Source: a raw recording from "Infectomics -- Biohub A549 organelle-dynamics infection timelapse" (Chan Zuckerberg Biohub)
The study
Live A549 human lung adenocarcinoma cells are imaged in 3D over time on Mantis, a label-free and light-sheet microscope, to follow organelles with and without virus. With this marker the archive lists 6 uninfected fields (well C2) and 30 dengue fields (MOI 5, five wells).

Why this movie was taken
It is one of the uninfected control fields, no virus or vehicle added; nobody chose it for what it shows. Row C wells look unlike row D whatever their label, so an unrecorded treatment is possible. Left: fluorescence, green = SEC61B (endoplasmic reticulum), magenta = pAL40 (viral infection reporter). From general knowledge, not the record, such sensors are anchored in the ER and move into the nucleus once cut by the viral protease. Right: label-free phase of the same field, one plane. 67 frames, 30 min apart, 3 to 36 h after the plate's other wells were infected (taking the archive's clock as the first frame); 0.227 µm per pixel. Fluorescence is a projection that may miss part of the cells' depth, at gamma 0.7 and fixed contrast; the brightest parts can saturate. Bleaching, drift and focus are uncorrected. Fields of one well can overlap.

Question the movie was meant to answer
Without added virus, how do cell shape, behaviour, ER and reporter signal look over this period, and does anything change?

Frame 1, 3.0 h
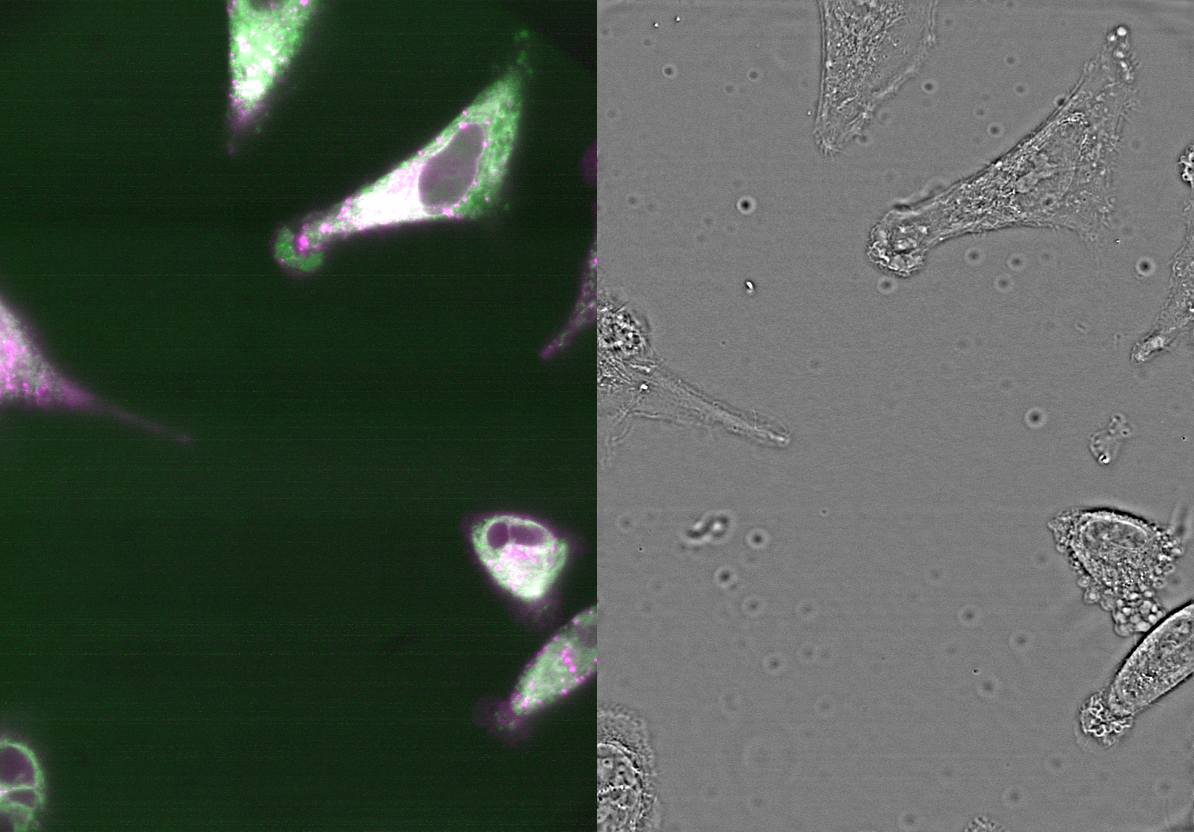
These are A549 lung carcinoma cells, epithelial in origin but plated so sparsely that most have free edges and can crawl as individuals. SEC61B, a subunit of the ER translocon complex, marks the membrane network where secretory and membrane proteins are made, including the nuclear envelope. The pAL40 reporter probably sits in this same membrane until a viral protease cuts it and frees a fragment to enter the nucleus. With no virus added, the field tests how stable ER, shape and reporter are by themselves.

The reporter is still mainly cytoplasmic: it overlaps the dense ER beside the nucleus, while nuclei remain dark or only dimly filled, perhaps by out-of-focus light. Its bright puncta, poor in SEC61B, may be lysosomes or aggregates, so not all of it follows the ER. The large spindle-shaped cell is polarized, with dense ER beside its nucleus, sparser ER in its broad end and a ruffled knob at its narrow end; one frame cannot say which end leads. Cells already differ: the compact cell lower down has blebs or vesicles along its edge and two nuclear profiles separated by an SEC61B-lined partition, so it is either binucleate or has a deeply folded nucleus. Its blebbing could be stress or motility, and is present without added virus.

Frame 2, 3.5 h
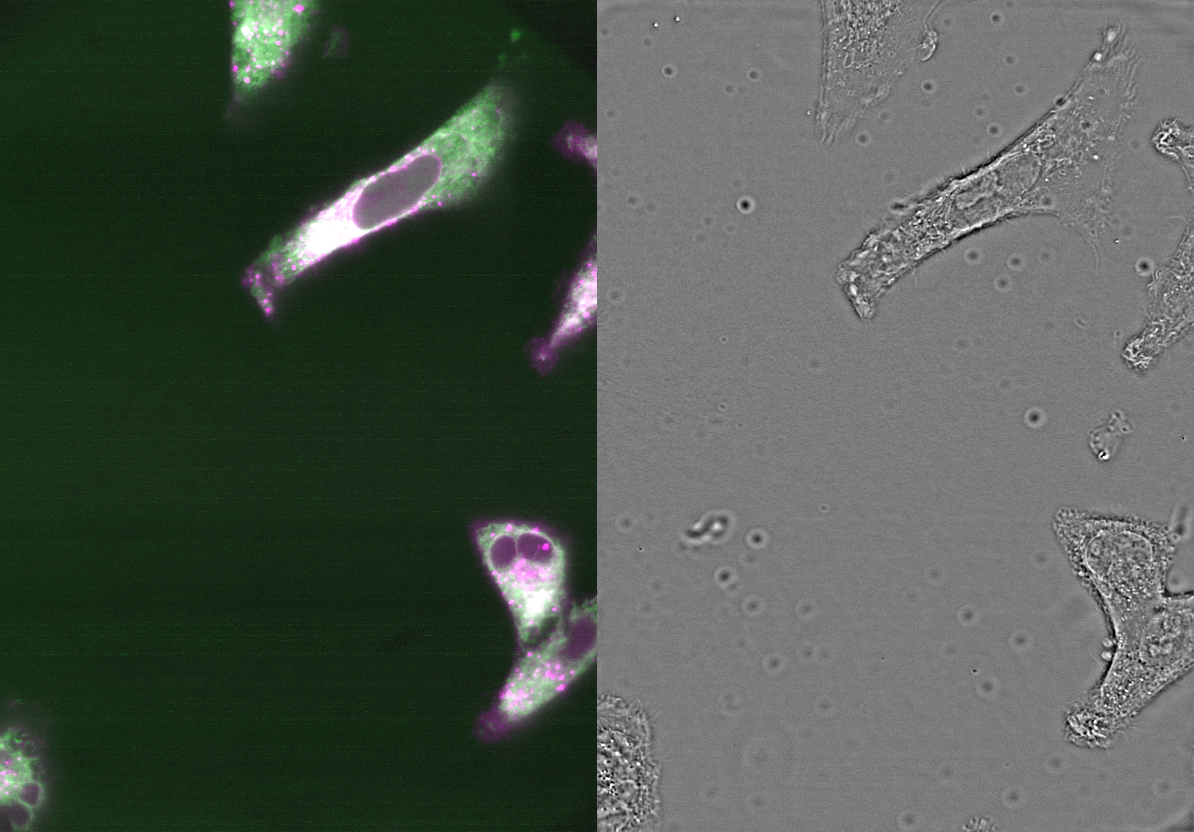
The cells are crawling, and the large spindle cell now shows its direction: the narrow end leads. That end has pushed several micrometres forward, and the nucleus has followed by roughly 13 µm, lengthening along the narrowing cell body, while debris on the substrate stayed put. The broad end is the rear: SEC61B-rich ER has pulled forward and left thin, fibre-fringed membrane that still adheres, probably awaiting release by actomyosin contraction. The dense ER moved with the nucleus, keeping its place ahead of it.

The cell at the opposite side has withdrawn its long process and left the field, as expected of a released tail.

The compact cell has lost its blebs, spread, and now abuts its neighbour, so the blebbing was reversible and not a commitment to death. Its two rounder nuclear profiles make binucleation more likely, though lobing remains possible. The reporter stays mainly cytoplasmic, with no clear nuclear gain: vigorous shape change alone has not visibly shifted it.

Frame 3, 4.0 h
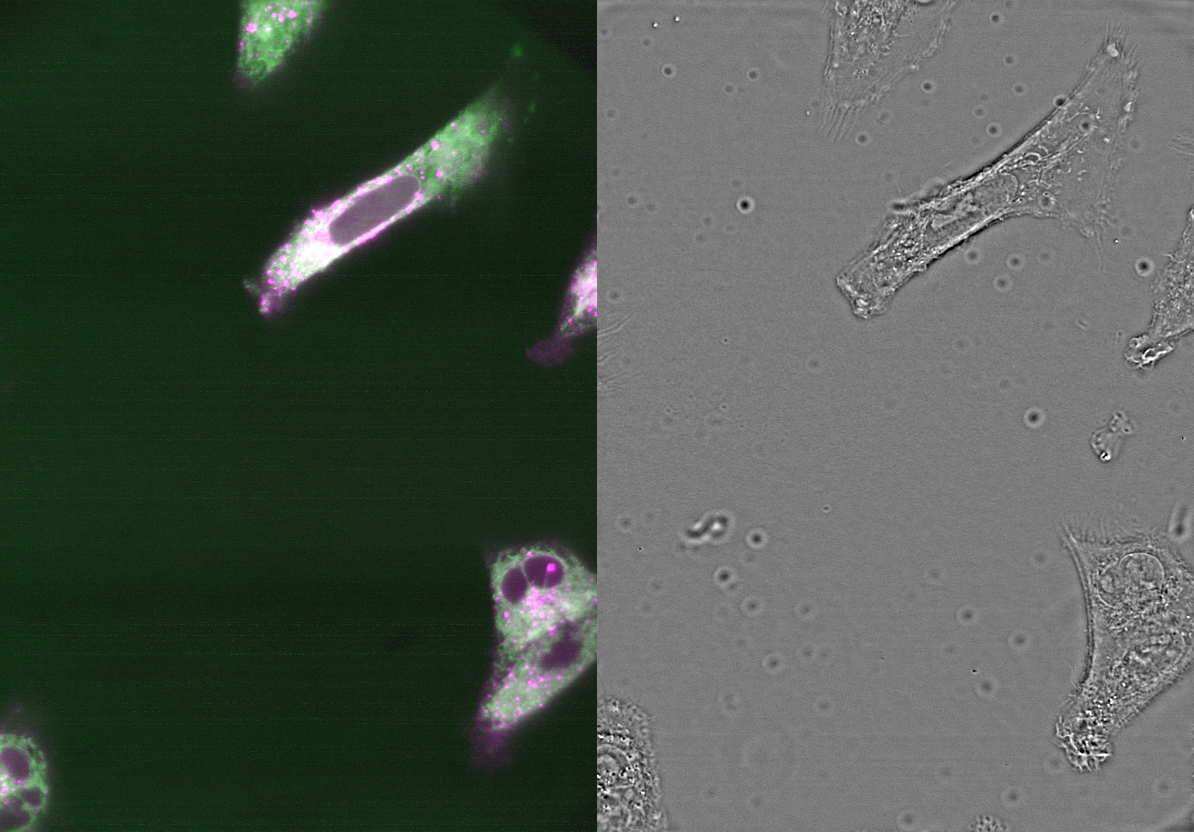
The spindle cell is still crawling, but its front and body are out of step: the leading tip has stalled while the nucleus has slid another 6 µm or so forward and narrowed. This compresses the dense ER between nucleus and tip. The rear ER has also advanced, but thin membrane and fibres still hold the tail, so actomyosin is probably pulling the body forward between adhesions.

The compact cell has moved toward its neighbour, leaving retraction fibres, and spread so that its ER looks more open. The gap between them has closed, and the neighbour's ruffled end has advanced the same way, so the pair may be moving together. Both nuclear profiles persist. The bright reporter punctum has travelled with one, probably in a nuclear fold or above it.

The cell at the side edge has flattened its knob into a fan filled with reporter but almost without SEC61B, so some reporter is probably cytosolic or at the plasma membrane. Nuclei show no clear gain.

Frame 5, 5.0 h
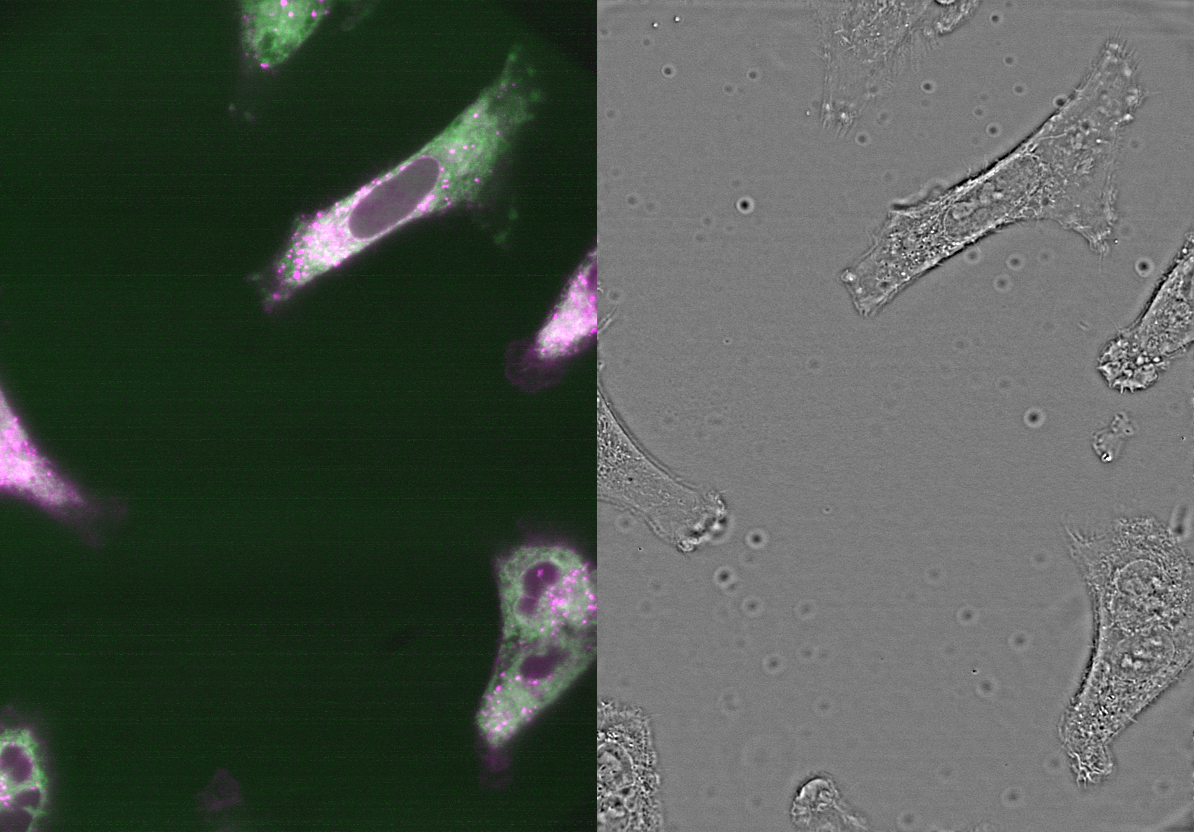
The spindle cell's forward run has reversed inside a nearly fixed outline. Its narrow tip has stayed put while the nucleus has slid back about 4–5 µm toward the broad end and widened, and SEC61B-rich ER has re-entered the corners of that end. Probably the tail adhesions held and tension between the two ends was rebalanced, relaxing the compressed ER. So my earlier view of the broad end as a rear awaiting release was too firm; polarity is not settled.

Elsewhere migration is brisk. A reporter-rich cell enters from the side opposite, advancing roughly 10 µm in the last half hour and covering a piece of debris. Its thin front, like the side-edge cell's advancing fan, contains reporter but little SEC61B. The top cell withdraws, leaving fibres and specks of membrane.

The compact cell's two nuclear profiles have become smaller and now look joined, which favours a lobed nucleus, though cell flattening or depth could mislead. No nucleus clearly gains reporter.

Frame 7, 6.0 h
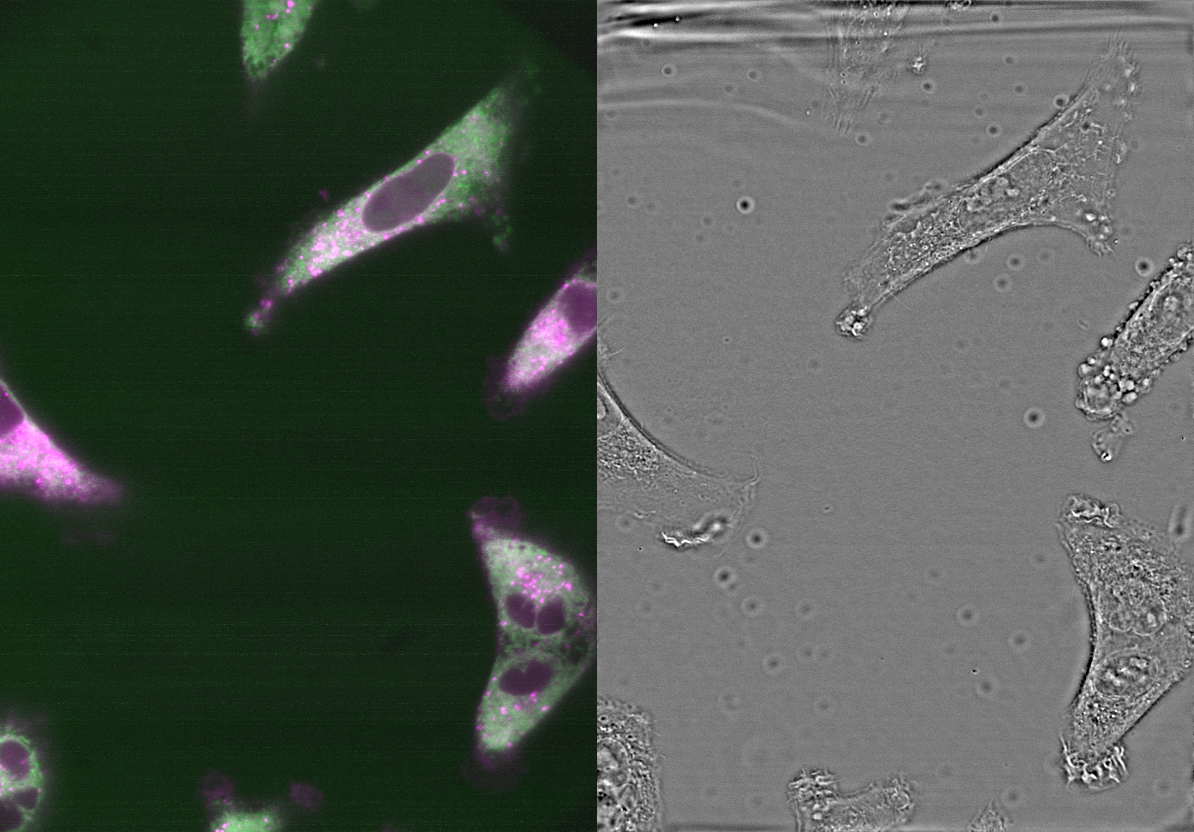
The compact cell is repolarizing away from its neighbour. It first put out a small reporter-containing, SEC61B-poor lobe from its free upper corner, then broadened it into a ruffle as ER filled the base. Meanwhile its nuclear profiles slid about 6 µm toward the neighbour, and the reporter puncta now cluster between nucleus and ruffle. Migrating fibroblasts similarly move the nucleus rearward when polarizing, so centrosome-linked organelles may be reorienting here. The neighbour ruffles at its opposite end, so my suggestion that the pair moves together now looks unlikely. The two profiles have rounded up again across an SEC61B partition, leaving lobing versus binucleation open.

The spindle cell's nucleus has drifted another 3 µm or so toward the broad end, while its narrow end has thinned to a stalk and knob reaching a few micrometres farther. It may be becoming a tail, but the broad end has not advanced.

The side-edge cell advances while blebbing, so blebbing accompanies movement here. Its newly visible nucleus stays dimmer than its reporter-rich cytoplasm.

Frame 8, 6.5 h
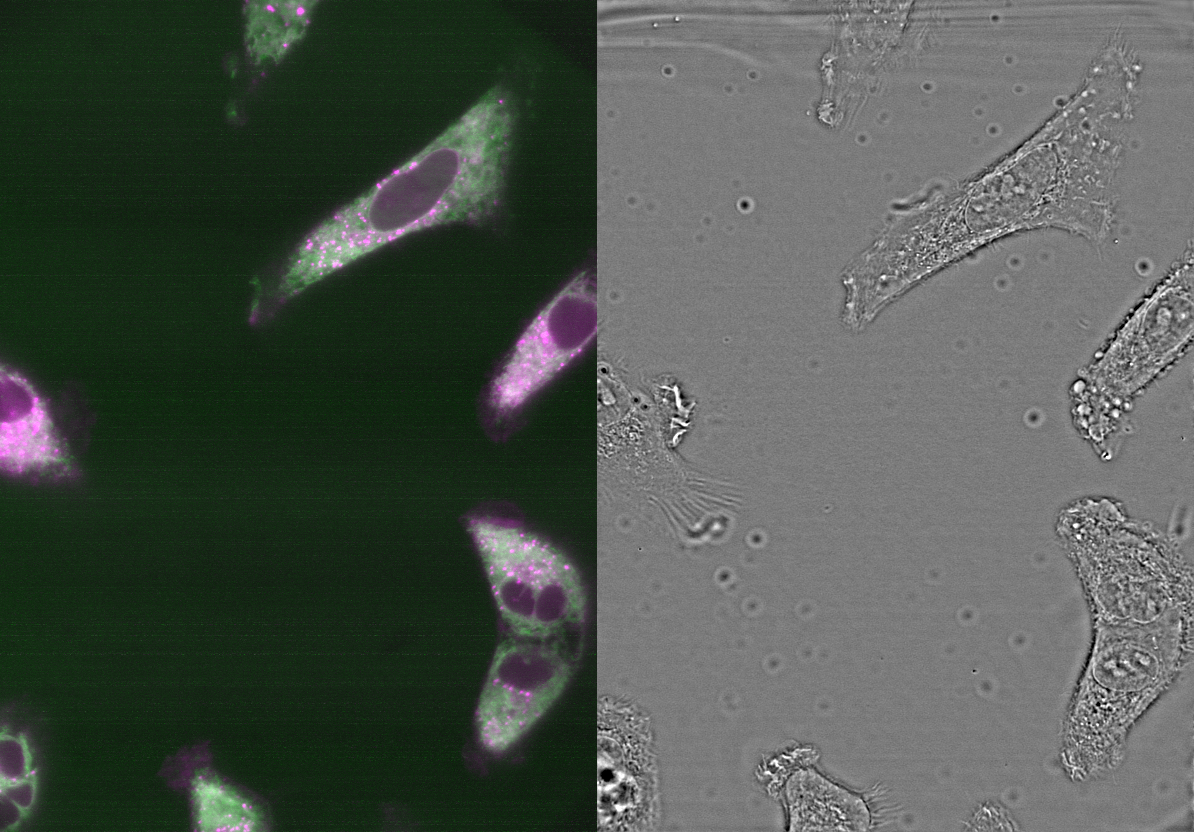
The reporter-rich cell is turning by swapping one front for another. Its former leading edge has withdrawn roughly 8 µm, leaving a brush of retraction fibres still attached at the old margin, while a new ruffle has formed on its adjacent flank. That fresh lamella is faintly reporter-positive and nearly free of SEC61B, so protrusion again precedes ER entry. The nucleus still moved about 2 µm further into view, so the cell probably shifted protrusive activity sideways, perhaps through local Rac-driven actin assembly, rather than reversing.

The spindle cell's narrow end has re-spread from stalk and knob into a thin sheet, with an ER strand along its edge; this weakens my suggestion that it was becoming a tail. The nucleus has barely moved.

In the compact cell, both nuclear profiles have advanced 2–3 µm toward the broadened ruffle and the reporter puncta have dispersed, so the rearward nuclear shift was transient. Nuclei remain dimmer than the surrounding reporter-bearing cytoplasm.

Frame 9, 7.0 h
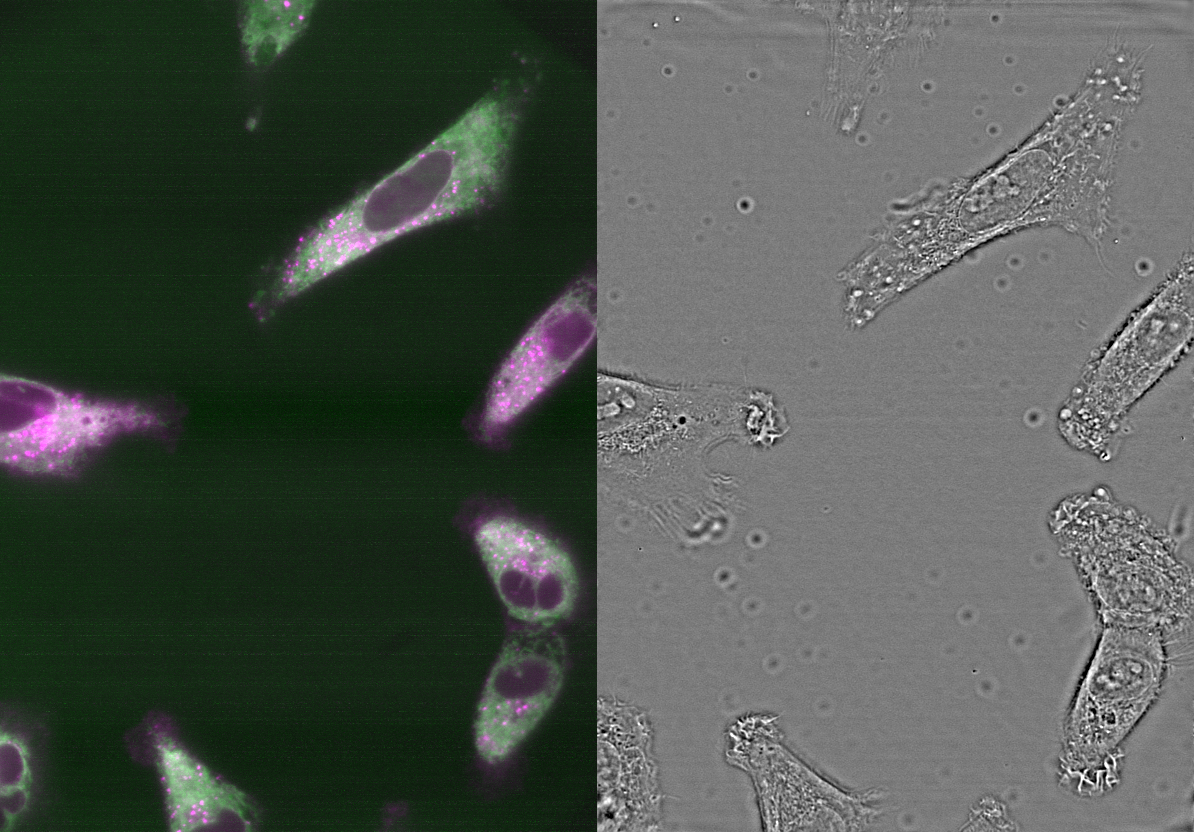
The reporter-rich cell has committed to its new front. The flank ruffle of half an hour ago is now an arm reaching about 18 µm farther, and the body is following: the nucleus has come several micrometres further into view and lengthened along the new axis. SEC61B-rich ER and reporter puncta already fill most of the arm, leaving only the ruffled tip ER-poor, so ER entry lags protrusion by less than one interval here, probably drawn along microtubules. Retraction fibres still hold the abandoned front, and the edge between the two fronts curves inward under tension. Small round voids in the arm's ER are probably vacuoles or lipid droplets.

The lower cell has also advanced about 9 µm behind its ruffle, bringing its nucleus into view. The compact cell and its neighbour ruffle at opposite ends while their ER thins near the shared contact, consistent with pulling apart, though they still touch. The spindle cell is nearly static. No nucleus clearly gains reporter.

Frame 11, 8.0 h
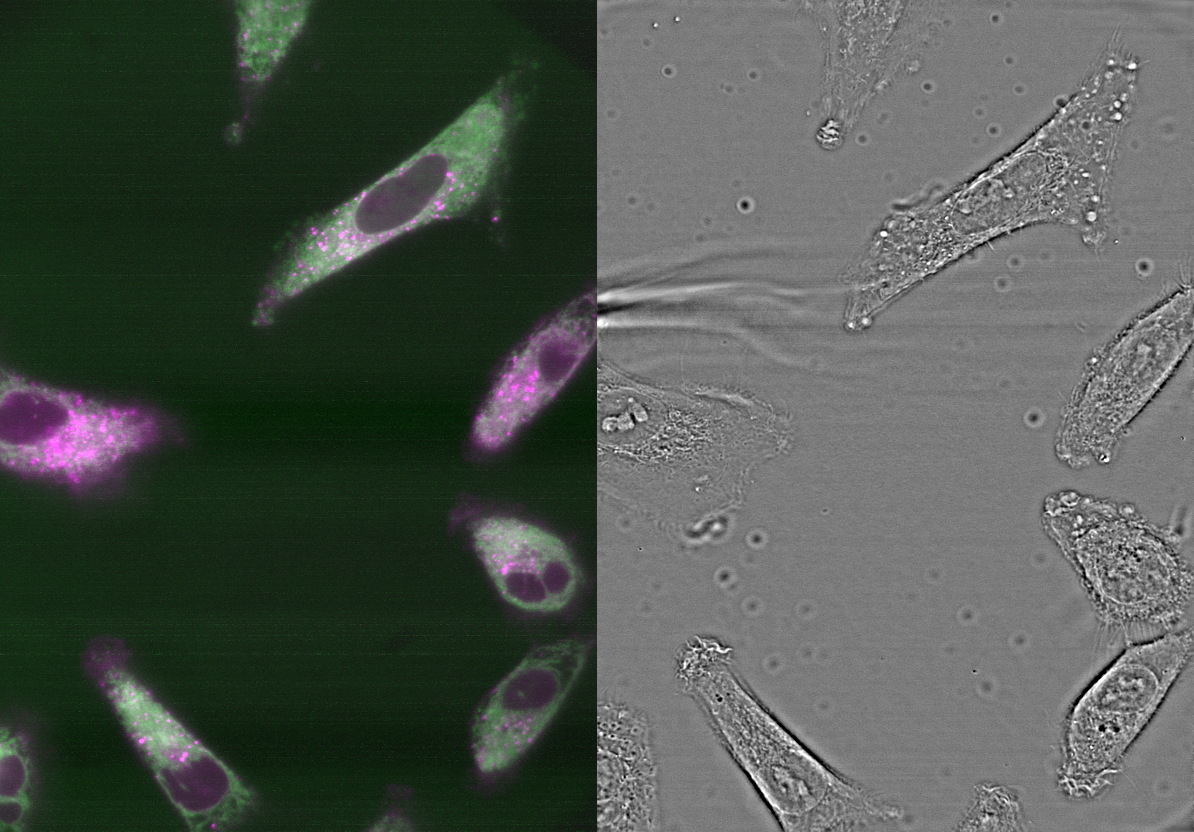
The reporter-rich cell has stopped extending its arm and is spreading sideways. Its ruffled tip flattened, and a thin lamella grew across the curved edge between the two fronts, again with faint reporter and little SEC61B. The nucleus still moved about 3 µm forward. "Committed" was therefore too strong at 7.0 h: the abandoned side is protrusive again, perhaps over adhesions left beneath its retraction fibres.

The lower cell shows the most persistent migration so far: its ruffle advanced roughly 20 µm in two equal steps while the nucleus moved about 10 µm, so the cell lengthened. Dense ER keeps up just behind the SEC61B-poor tip, and reporter puncta cluster ahead of the nucleus.

The compact cell and its neighbour have largely separated. Fibres now span a gap between them, and the neighbour's contact end has swung aside, supporting the pulling-apart reading and a weak junction. The spindle cell barely moves. Nuclei remain dimmer than the reporter-bearing cytoplasm.

